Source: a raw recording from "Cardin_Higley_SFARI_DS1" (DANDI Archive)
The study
MeCP2 regulates gene expression; its loss causes Rett syndrome and its excess causes MECP2 duplication syndrome. The authors used widefield calcium imaging in awake, head-fixed mice to compare large-scale neocortical activity in control, MeCP2 knock-down and MeCP2 overexpression animals.

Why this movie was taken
It is one recording of many, not chosen for its content. Mouse 102 (male, CRISPR MeCP2 knock-down); no stimulus listed. The dorsal neocortex, both hemispheres, is seen from above. GCaMP brightens with pooled neural activity; each pixel pools many cells. The authors corrected for blood-flow effects. Left: fluorescence, fixed contrast. Right: dF/F against each pixel's mean in this clip, -3.3% (black) to +3.0% (white), smoothed, with dim and noisy pixels damped. Midline and rear-vein changes are likely residual blood signal; mottling is noise. 200 frames, 0 to 59.7 s, about 0.3 s apart, each averaging 3 raw frames (10 Hz). Lines were subsampled and enlarged; no motion or bleaching correction was added. Scale not recorded; the view may be rotated or mirrored. Wheel speed (2 s means) is mostly 16-33 cm/s, lower at 14-18 s (8-10), 26-30 s (13, then 1) and 32-34 s (8). Face movement is highest at 14-16 s and lowest at 28-30 s.

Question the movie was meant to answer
How does fluorescence vary across the dorsal neocortex over time, and does any change accompany changes in running or face movement?

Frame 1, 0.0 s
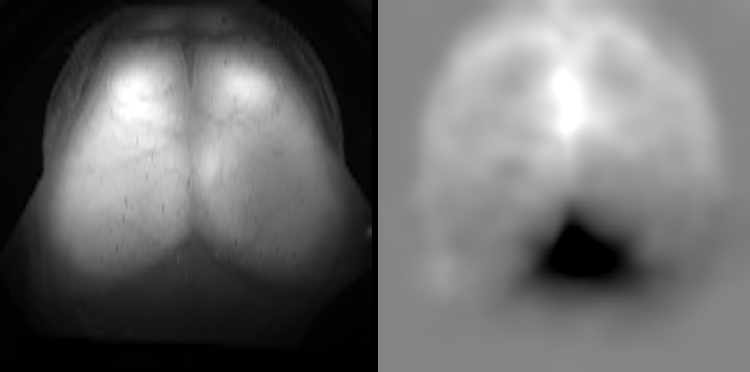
Two hemispheres of dorsal neocortex are working in an awake, running mouse, with GCaMP reporting calcium that enters neurons when they fire and receive synaptic input. Each pixel pools many cell bodies and much neuropil, so the signal follows populations in motor and frontal cortex anteriorly, somatosensory cortex in the middle and visual and retrosplenial cortex toward the rear. In other mice, running and facial movement accompany arousal, when acetylcholine and noradrenaline shift cortical excitability and motor and sensory feedback drive wide areas together. Here MeCP2, a chromatin-binding regulator of neuronal genes, has been knocked down; this clip can show how activity follows behaviour, but without a control it cannot isolate the effect of that loss.

The wheel record puts the mouse in sustained running. The cortex is modestly above its clip average in anterior and lateral regions of both hemispheres, while posterior cortex lies nearer its mean, so activity is probably somewhat raised frontally. The strongest extremes, a rise along the anterior midline and a deep fall where the rear veins meet, follow the large vessels and probably reflect residual blood volume or oxygenation. The bright anterior patches in raw fluorescence may reflect uneven expression or illumination, so they do not by themselves indicate greater firing.

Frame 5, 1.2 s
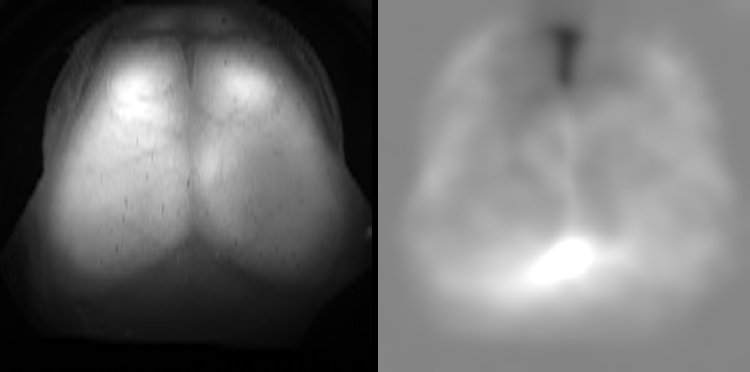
The cortex starts with a front-to-rear split that first deepens and then reverses within about a second. At 0.3 s posterior cortex of both hemispheres falls to roughly 0.6-1.7% below its mean, while frontal and central areas drop back but stay slightly above theirs. By 0.9 s most cortex is close to its mean, and by 1.2 s posterior and lateral areas on both sides are about 0.7-1.1% above it, with frontal cortex near its average. A shift shared by both sides could come from neurons coupled through callosal and thalamic connections or driven by common arousal input, but it is small, and residual blood signal could also be spread across both sides.

The rear venous confluence swings much further, from deeply below its mean to strongly above, with the last reversal taking only about 0.3 s. The anterior midline falls from raised to low more gradually over the same second. Such large vessel-centred changes are probably venous volume or pressure shifts rather than neuronal firing; surface landmarks show no sideways shift, although brain movement in depth or beneath the bone remains possible. The mouse remains in sustained running, and two-second wheel averages cannot tie these sub-second changes to individual strides. The earlier frontal elevation was therefore brief, not a steady running state.

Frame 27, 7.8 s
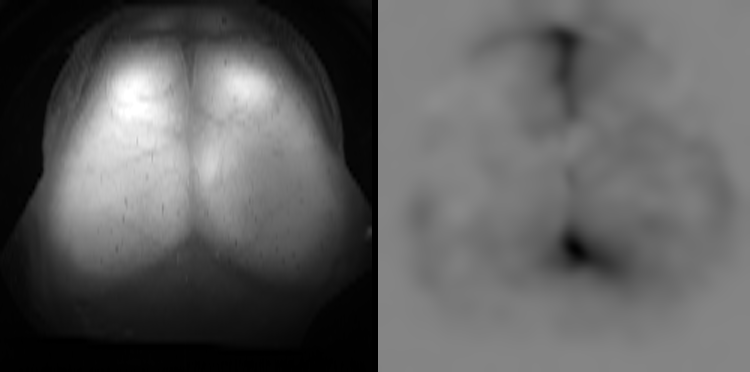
Posterior cortex of both hemispheres rises strongly together from 2.1 s and peaks near 2.7 s at almost 3% above its mean, while medial frontal cortex stays near its mean. The rise spans the visual and retrosplenial territories and reaches the lateral margins, so synchronous population activity, perhaps driven by thalamic or arousal input, could contribute. It is most intense along the rear border, however, where the transverse sinuses run and meet, so residual blood signal probably contributes too. By 3.3 s it has faded to a weaker, broader elevation that includes medial frontal-motor cortex, more in one hemisphere, and by 4.5 s most cortex is near its mean.

Broad, weaker elevations return at about 5.1 and 5.7 s, the second with the venous confluence strongly raised. At 6.9 s frontal, central and posterolateral cortex of both hemispheres rise together by about 1.4-1.9% while the confluence is close to its mean. Signal spreading from the confluence cannot explain that rise, which makes it the better candidate for shared neuronal activity here, although the anterior midline is also raised. By 7.8 s both hemispheres sit slightly below average, with the confluence now deeply low. The wheel averages still show sustained running, so these second-scale swings do not follow a start or stop in locomotion; shorter movements cannot be excluded.

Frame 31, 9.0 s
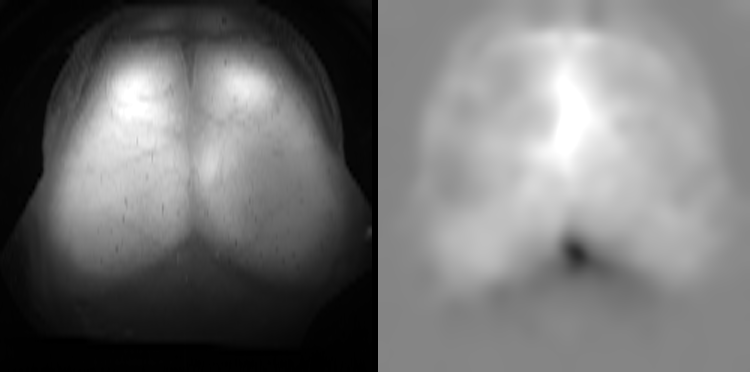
Both hemispheres swing from a shared trough to a shared rise in roughly half a second, probably because their populations leave a quieter phase together. Cortex sinks slightly below its mean through 8.4 s, with roughly mirror-image dips in central, probably sensorimotor, and posterolateral areas. By 8.7 s most of it is above average, and by 9.0 s the rise is stronger in medial frontal-motor and posterior, probably visual, territories, while a central-lateral patch in one hemisphere lags.

Recruitment this fast and bilateral suits GCaMP reporting a synchronous burst, perhaps driven by thalamic, callosal or arousal input. Unlike the 2.4 s event, the venous confluence stays low while cortex rises, so signal spreading from there cannot explain it. The peak, however, lies on the anterior midline, which was deeply low just before, so sinus blood or brain movement probably exaggerates the medial component. Running continues on average, giving no locomotor transition to explain the rise.

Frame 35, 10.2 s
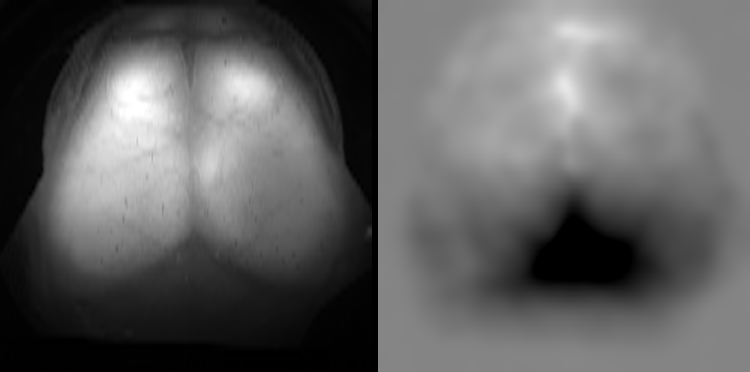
The shared cortical burst ends unevenly: posterior cortex falls from above to below its mean within about a second, while frontal-motor and central cortex stay modestly raised. At 9.3 s the burst still holds, strongest in central and posterior, probably sensorimotor and visual, cortex of one hemisphere. By 9.6 s it has weakened widely, and that posterior patch outlasts its counterpart before fading by 10.2 s. Neurons probably return toward baseline firing as their shared drive ends, and GCaMP's slow calcium unbinding smooths the decline.

The much deeper fall starts at the venous confluence and widens into medial posterior, probably retrosplenial, territory on both sides. This vessel-centred spread suggests incompletely corrected haemoglobin absorption as venous blood accumulates, or brain movement, more than neuronal silencing. Dilation following the burst could contribute, but one event cannot show that. The shallower posterolateral dips, partly separate from the confluence, could include genuine quieting. Running continues on average, so no locomotor transition explains the front-to-rear split.

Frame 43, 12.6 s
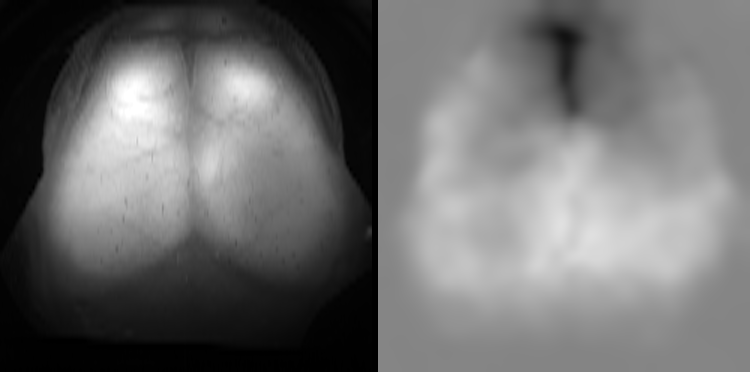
Central and medial cortex on both sides, probably sensorimotor and then retrosplenial, starts a new shared rise at about 12.0 s after nearly two seconds of weak, shifting activity. At 12.0 s central areas reach roughly 1% above their mean while the venous confluence is still deeply low. At 12.3 s the medial areas flanking the midline brighten further, along with a posterolateral, perhaps visual, patch in one hemisphere. By 12.6 s posterior and lateral cortex of both hemispheres is elevated, while medial frontal cortex is at or below its mean. Because the rise begins while the confluence is low, it probably includes synchronous population activity, perhaps through thalamic or callosal coupling.

The later spread is less certain, since the confluence rebounds and the anterior midline plunges in the same 0.3 s, suggesting a venous pressure shift. The broad posterior fall at 10.2 s also shrank to a small core by 10.5 s, too fast for slow vasodilation, so my suggestion of dilation after the burst now looks unlikely.

The wheel average falls from 28 to 17 cm/s in the window that begins at 12 s, so the rise could accompany some slowing, but two-second means cannot order the two.

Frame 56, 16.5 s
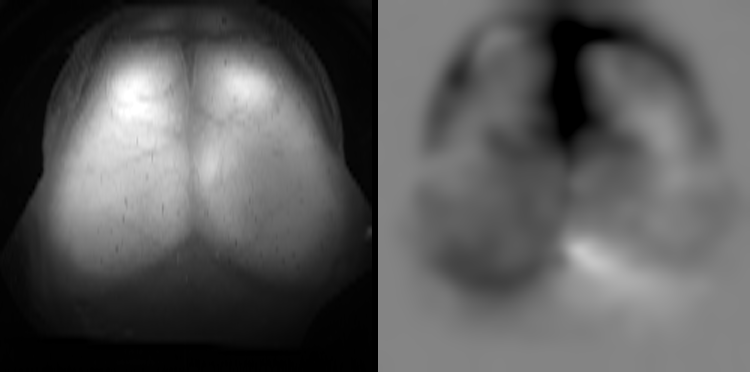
The cortex stays raised through the first two seconds of slowing and dips only in the second two, so slowing alone does not set its level. The 12.6 s elevation has gone by 13.2 s, and a bilateral rise at 13.5 s restores medial, probably retrosplenial, cortex to the same height while the venous confluence is slightly below its mean, so it probably includes population activity. As the mouse slows to 8 cm/s and face movement peaks, at 14-16 s, posterior cortex rises again from 14.7 s, reaching about 2% in one hemisphere at 15.0 s. Facial motor and sensory drive or arousal could contribute, but the confluence surges far more, making a neuronal share harder to judge.

By 15.9 s one hemisphere has fallen below its mean while lateral cortex of the other stays raised; by 16.5 s, with running still near 10 cm/s and face movement lower, medial and posterior areas of both are low, more deeply in the first. Reduced arousal or facial drive could quiet these neurons. The anterior sinus and frontal rims darken together as the confluence fades lopsidedly, which suggests venous redistribution; surface landmarks show no sideways shift. The neuronal part of the dip remains uncertain.

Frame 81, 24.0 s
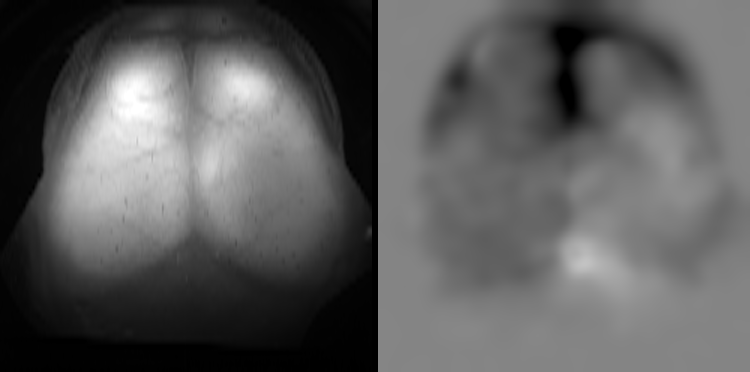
The cortex completes its fall at 16.8 s, when central, posterior and frontal areas of both hemispheres are all about 1-2% below their means, the lowest whole-cortex level so far. Reduced arousal during slow running could quiet these neurons, but the anterior midline and the venous confluence are now both deeply low, so residual blood signal probably deepens the fall. It has largely lifted by 17.4 s, and a brief surge at 17.7 s is centred on the confluence. As sustained running resumes after 18 s, activity is weak and shifting: frontal cortex sits slightly above its mean at 18.9 and 20.4 s, while posterior cortex is lower, reaching more than 1% below at 19.5-19.8 s. At 21.6 s posterolateral, probably visual, areas rise slightly on both sides while the confluence is low, so synchronous population activity is more plausible there. By 22.8 s most of the cortex is near or just above average.

At 24.0 s the lopsided state of 16.5 s returns almost exactly: the anterior sinus and frontal rims darken, one hemisphere dips and lateral cortex of the other is relatively spared. This repeated geometry follows vessels and the cortical edge and suggests a recurring venous shift, perhaps with posture, since surface landmarks do not shift sideways. Because it recurs during sustained running, outside the facial-movement peak, any link between the 16.5 s dip and behaviour looks weak.

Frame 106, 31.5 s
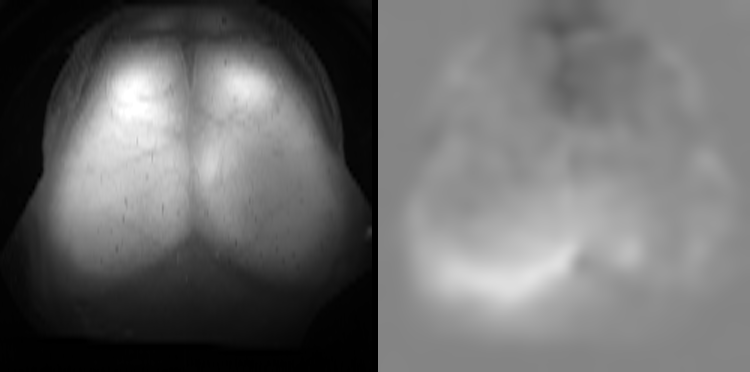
The cortex falls into its deepest shared dip as the mouse nearly stops, probably because limb areas and wider neuronal populations lose locomotor and arousal drive. A first whole-cortex dip, deepest posteriorly, comes at 26.7-27.0 s with the venous confluence also low. At 27.6 s, with running averaging 13 cm/s, the confluence has reversed and mirror-image dips appear in central, probably sensorimotor, and posterolateral cortex. From 28.5 to 29.1 s, with running averaging 1 cm/s and face movement at its lowest, most of both hemispheres is low. The two central patches fall by more than 3%, while anterolateral frontal islands are relatively spared. Posterior cortex is back above its mean by 29.7 s and central cortex by 30.0 s, inside or at the end of the near-stop window, so the dip does not last as long as the low wheel average; an early return of arousal or movement could explain that.

The matched patches lie away from the main sinuses, which favours neuronal quieting. The anterior midline also plunges while the confluence stays high, so blood signal probably deepens the dip: in mice expressing activity-independent GFP, fluorescence rises by about 1% at running onset through vessel changes alone [PMC12119086]. This is the clearest match to behaviour so far, but it is one stop.

At 31.5 s the posterior border of one hemisphere rises along its transverse sinus, so a neuronal origin is doubtful.

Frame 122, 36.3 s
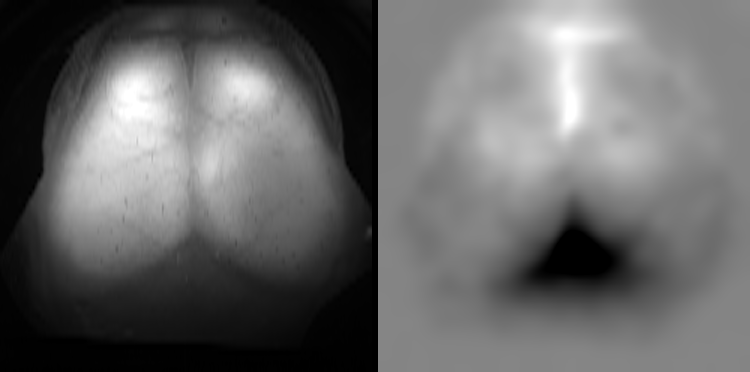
The cortex splits front to rear around the time the mouse slows again to about 8 cm/s, then recovers broadly, but blood signal dominates the swing. From 31.8 to 35.1 s the venous confluence is strongly raised, and the anterior midline is low for most of that time, beginning before the slow window and outlasting it. Venous redistribution is probable, as surface landmarks do not shift sideways; the retrosplenial brightening around the confluence therefore cannot be read as firing.

Frontal cortex dips beside the low midline, and between 33.3 and 33.9 s matched central, probably sensorimotor, patches are low on both sides, by nearly 2% at 33.6 s. Reduced locomotor drive could quiet these neurons, as proposed for the stop near 29 s. This second slowing supports that link, yet nearly the same map of vessels and cortex accompanied both, so a shared artefact remains possible, and the central dip fills only the end of the slow window.

By 35.4 s, after the slow window, most cortex is raised by about 1-2% while the confluence is near its mean, making renewed population activity more plausible, although the anterior midline is already raised. From 35.7 s the vessels have reversed, but the central areas stay raised by more than 1% on both sides through most of the next half second and at 36.3 s.

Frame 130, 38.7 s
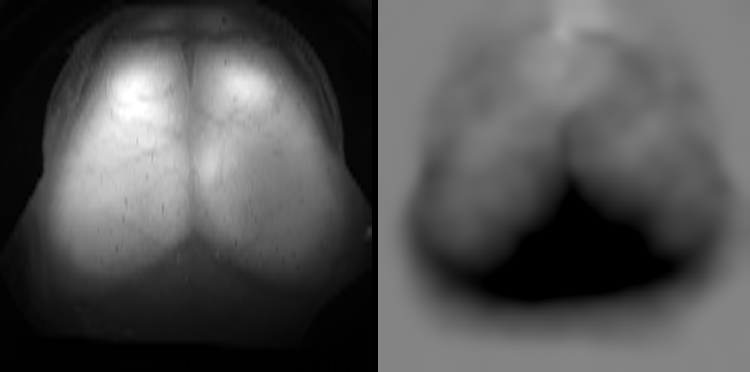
Posterior cortex on both sides sinks progressively from about 37 s and then drops by roughly another 1% between 38.4 and 38.7 s, probably through a venous pressure shift more than neuronal silencing. The fall is centred on the venous confluence, already deeply low, and both transverse-sinus borders, and extends into retrosplenial and posterior visual territory. The final step within about 0.3 s is fast for calcium clearance and GCaMP unbinding. The rest of the cortex also dips slightly, which could include some genuine quieting.

Before this, the central, probably sensorimotor, areas of both hemispheres stay raised, peaking at about 1.5-1.8% at 36.9 s and leaving a trace to 38.4 s, consistent with activity during resumed running. The anterior midline swells over medial frontal cortex at 36.9-37.2 s, then narrows by 37.5 s, again too abruptly to read as firing.

Running continues on average, and the central areas are relatively spared, unlike during the stop near 29 s. The rear-border pattern closely resembles the 2.4 s rise with its sign reversed, weakening the neuronal reading of that event.

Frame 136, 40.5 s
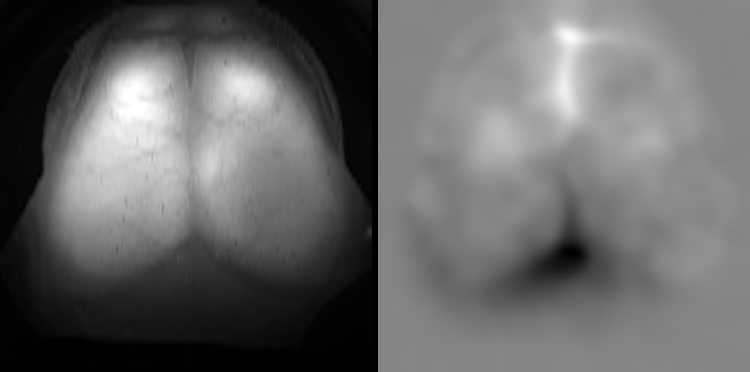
Central, probably sensorimotor, cortex regains modest activity while the posterior fall drains back to the venous confluence. One hemisphere's central patch emerges at 39.0 s, peaks near 39.6 s, weakens by 40.2 s and is raised again at 40.5 s, when a fainter counterpart appears in the other. Both lie away from the main sinuses, so neurons receiving limb feedback or motor drive during running could contribute, although the changes are small.

The posterior recovery is not a smooth return of firing. The low region shrinks until 39.6 s, widens slightly through 40.2 s, then collapses to a small core within 0.3 s, uncovering retrosplenial and visual cortex near its mean. The anterior midline stays raised throughout but fades and rebounds within a few tenths of a second. This stepwise change along connected sinuses favours venous shifts or brain displacement, as proposed for the plunge's onset, so posterior silencing remains unproven. Running averages show no matching transition.

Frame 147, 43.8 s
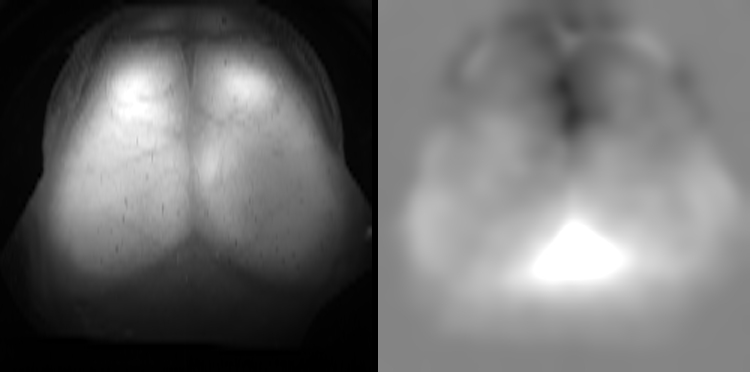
Central, probably sensorimotor, cortex on both sides stays modestly active at 41.1 s, then loses its distinct patches by 41.7 s, leaving only a weak, broad elevation. Neurons engaged by running could briefly fire together and then fall out of step, though the change is small.

The large swings that follow are probably venous or mechanical. The venous confluence is briefly raised at 41.4 s, deeply low at 42.0 s, raised at 42.6-42.9 s, low at 43.2-43.5 s and strongly raised at 43.8 s. The anterior midline fades from raised to low by 42.9 s, rebounds at 43.2 s and is low again at 43.8 s, so it moves opposite to the confluence in the last swings. Such reversals could be breathing or running movements sampled too slowly to follow. At 43.8 s the frontal margins carry paired raised and lowered bands, but surface landmarks there do not shift sideways, so vessel or fluid changes at the cortical edge are as likely as displacement. Lateral and posterolateral cortex rises on both sides and may include real activity, but it shares this moment.

Because front and rear can seesaw, a low confluence does not rule out artefact as firmly as I argued at 9.0 and 12.6 s. Running continues on average.

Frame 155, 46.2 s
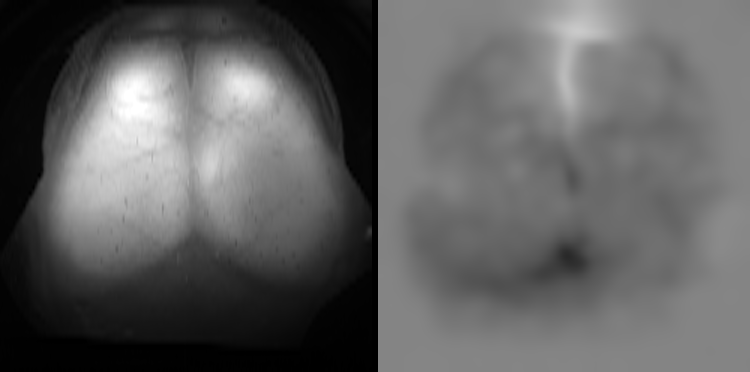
Posterolateral cortex on both sides, probably visual and neighbouring association areas, becomes active together, most likely through shared thalamic, callosal or arousal drive. At 44.1 s these broad, matched patches reach about 1.6% above their means just as the venous confluence drops from strongly raised to near its mean, so signal spreading from the confluence cannot explain them. This strengthens the neuronal reading of the lateral rise at 43.8 s, although a bright frontal margin and low anterior midline show that vascular or edge changes continue; surface landmarks do not shift sideways. The patches persist at 44.4 s, and by 44.7 s only a weak lateral elevation remains, a decline compatible with falling calcium and GCaMP unbinding.

Central, probably sensorimotor, areas stay slightly raised on both sides at 45.0 s, then fade. The confluence brightens briefly at 45.3 s without a matching cortical rise, fitting a local venous change. By 46.2 s most cortex dips shallowly, more posterolaterally in one hemisphere; neurons may be quieting, but the confluence falls too. Running continues on average, so neither change marks a locomotor transition.

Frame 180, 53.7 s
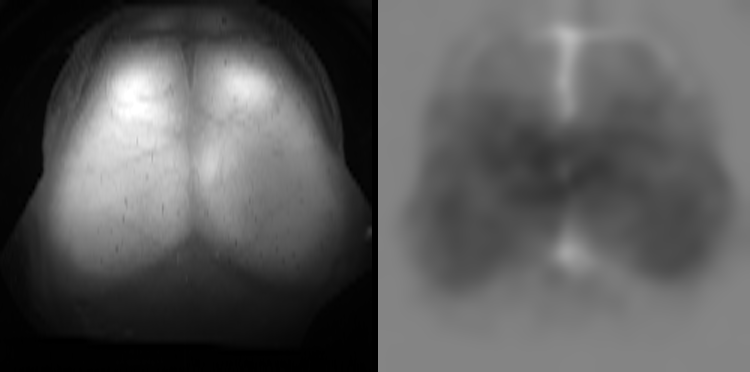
Central, probably sensorimotor, and posterolateral, probably visual, populations on both sides enter a strong shared dip by 53.7 s, most likely because synchronous drive is briefly withdrawn. These areas fall about 1.5% below their means, while frontal cortex is less affected. The anterior midline and venous confluence are slightly raised, so low signal spreading from them cannot explain the dip, although uncorrected blood absorption within the cortex could deepen it.

It is not the first dip of this interval. At 46.5 s the whole cortex drops by about 1.4% on average, with the confluence and rear borders deeply low, so blood signal probably contributes there, and it has partly recovered by 47.1 s. At 49.2-50.1 s matched posterolateral areas rise while frontal and central cortex falls. The rise resembles the one at 44.1 s and may be visual-area activity, but the low anterior midline and high confluence also fit the front-to-rear seesaw. Central cortex then stays mostly 0.5-1% below its mean through 51.3 s, when the dip is shared more widely, and is near its mean by 52.5 s, so 53.7 s is a new drop rather than one long decline.

Running averages 33 cm/s around 53.7 s, so a shared dip does not require stopping; the earlier locomotor link looks less specific, although the central fall near 29 s was about twice as deep.

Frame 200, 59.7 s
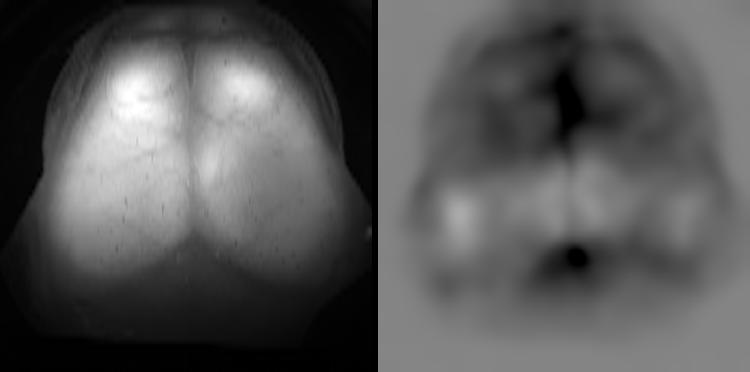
Medial posterior and lateral populations on both sides rise together at 59.1-59.4 s and are already fading as the clip ends, while frontal and central areas sink. A medial, probably retrosplenial, band peaks at about 1% above its mean at 59.1 s. Lateral patches, perhaps visual or association cortex, follow at 59.4 s, reaching about 1.4% on one side and 0.6% on the other. By 59.7 s only one lateral patch is clearly above its mean; the band is near its mean and the other patch just below, and they stand out because the cortex around them is low. Shared thalamic or callosal drive could produce such a brief matched rise. The anterior midline and venous confluence become deeply low as it peaks, and a thin dark midline vessel divides the medial tissue, so signal spreading from these vessels cannot explain it. The frontal dip adjoins the low anterior sinus and may be partly vascular or mechanical.

Posterolateral cortex had partly recovered from the 53.7 s dip by 54.6 s, when the transverse sinuses brightened, but frontal and central areas stayed low beside a plunging anterior midline until 55.2 s. A posterior and central dip from 56.4 s became broad by 57.3-57.6 s, as deep centrally as at 53.7 s, but darkening of the whole midline makes neuronal quieting uncertain. By 58.8 s cortex was near its mean.

The two vessel regions can fall together, so the seesaw I described is not a fixed pattern. Running averages show no transition; across the clip, most cortical swings lack a behavioural match.

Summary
Neurons linked across the hemispheres by callosal, thalamic and neuromodulatory pathways can raise or lower calcium together, and GCaMP reports their pooled activity. In this knock-down mouse, cortex shows brief changes of a few percent, often matched between hemispheres. The largest rise, at 2.1-3.0 s, is posterior and hugs the rear sinuses; broad rises at 6.9 and 9.0 s come while the venous confluence is near or below its mean. Cortex dips widely at 16.8, 28.5-29.4, 46.5, 53.7 and 57.6 s. The deepest of these comes when the mouse almost stops and has reversed by 30.0 s. Central, probably sensorimotor, areas rise at 35.4-36.9 s and more weakly at 39.6-41 s. Posterolateral areas rise together at 44.1 s, and a retrosplenial band and lateral patches rise briefly at 59.1-59.4 s while frontal cortex falls. The largest swings follow the anterior midline and rear venous confluence, often reversing within 0.3 s, so they are probably mostly venous; surface landmarks show no sideways shift, though movement in depth or beneath the bone remains possible. Raw fluorescence barely changes. One clip cannot assign any of this to MeCP2 loss.

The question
Partly. Fluorescence varies regionally, often bilaterally: a frontal bias at 0.0 s, a front-to-rear split at 10.2 s, a one-sided rear-border rise at 31.5 s, central patches at 40.5 s and matched posterolateral patches at 44.1 s. The clearest behavioural match is the dip at 28.5-29.4 s, when running averages 1 cm/s and face movement is lowest, though posterior cortex is back above its mean by 29.7 s, before the wheel average recovers. The slowing at 32-34 s brings a smaller central dip near its end, but strong vessel changes confound both. During the slowing at 14-18 s cortex is raised at first, while face movement peaks, and low only afterwards; its lopsided 16.5 s pattern recurs at 24.0 s during running. The dip at 53.7 s comes during the fastest running. Across two-second windows, whole-cortex signal does not follow wheel speed (r about 0.1) and follows face movement only weakly (r about 0.4, not distinguishable from chance); frontal areas follow wheel speed modestly (r 0.4-0.5) but share the anterior midline's signal. In other recordings from the same dataset, a control mouse's central cortex rose with short running bouts, and an overexpressing mouse's stayed low through most of a long stop, so a locomotor component is plausible here, but this clip does not establish it.

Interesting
1. Matched posterolateral patches reach about 1.6% at 44.1 s, with the venous confluence near its mean; smaller, more lateral patches appear with a retrosplenial band at 59.4 s. They may be paired visual or association areas sharing callosal or thalamic drive. Moderately sure of neuronal activity at 44.1 s, less at 59.4 s and less of the source. Test with atlas registration, calcium-independent illumination and callosal silencing.

2. Central patches dip by more than 3% near 29 s and about half as far at 53.7 s during fast running, but are raised at 35.4-36.9 s. Sensorimotor populations may follow limb movements or arousal that the wheel average misses. Activity-independent GFP also changes by about 1% at running onset in other mice [PMC12119086], so blood signal may contribute. Low to moderate confidence. Test by aligning full-rate imaging to paw tracking, pupil size and many stops.

3. The anterior midline and venous confluence tend to change in opposite directions here, as at 0.0, 10.2 and 40.5 s, yet both are low at 16.8 and 59.7 s. In a recording of the same mouse at rest, and in control and overexpressing mice, the two regions instead rise and fall together. Breathing, venous pressure or movement in depth could combine in this clip. Fairly sure it is mostly non-neuronal, unsure of the mechanism. Test with GFP-only mice, respiration recording and focus tracking.

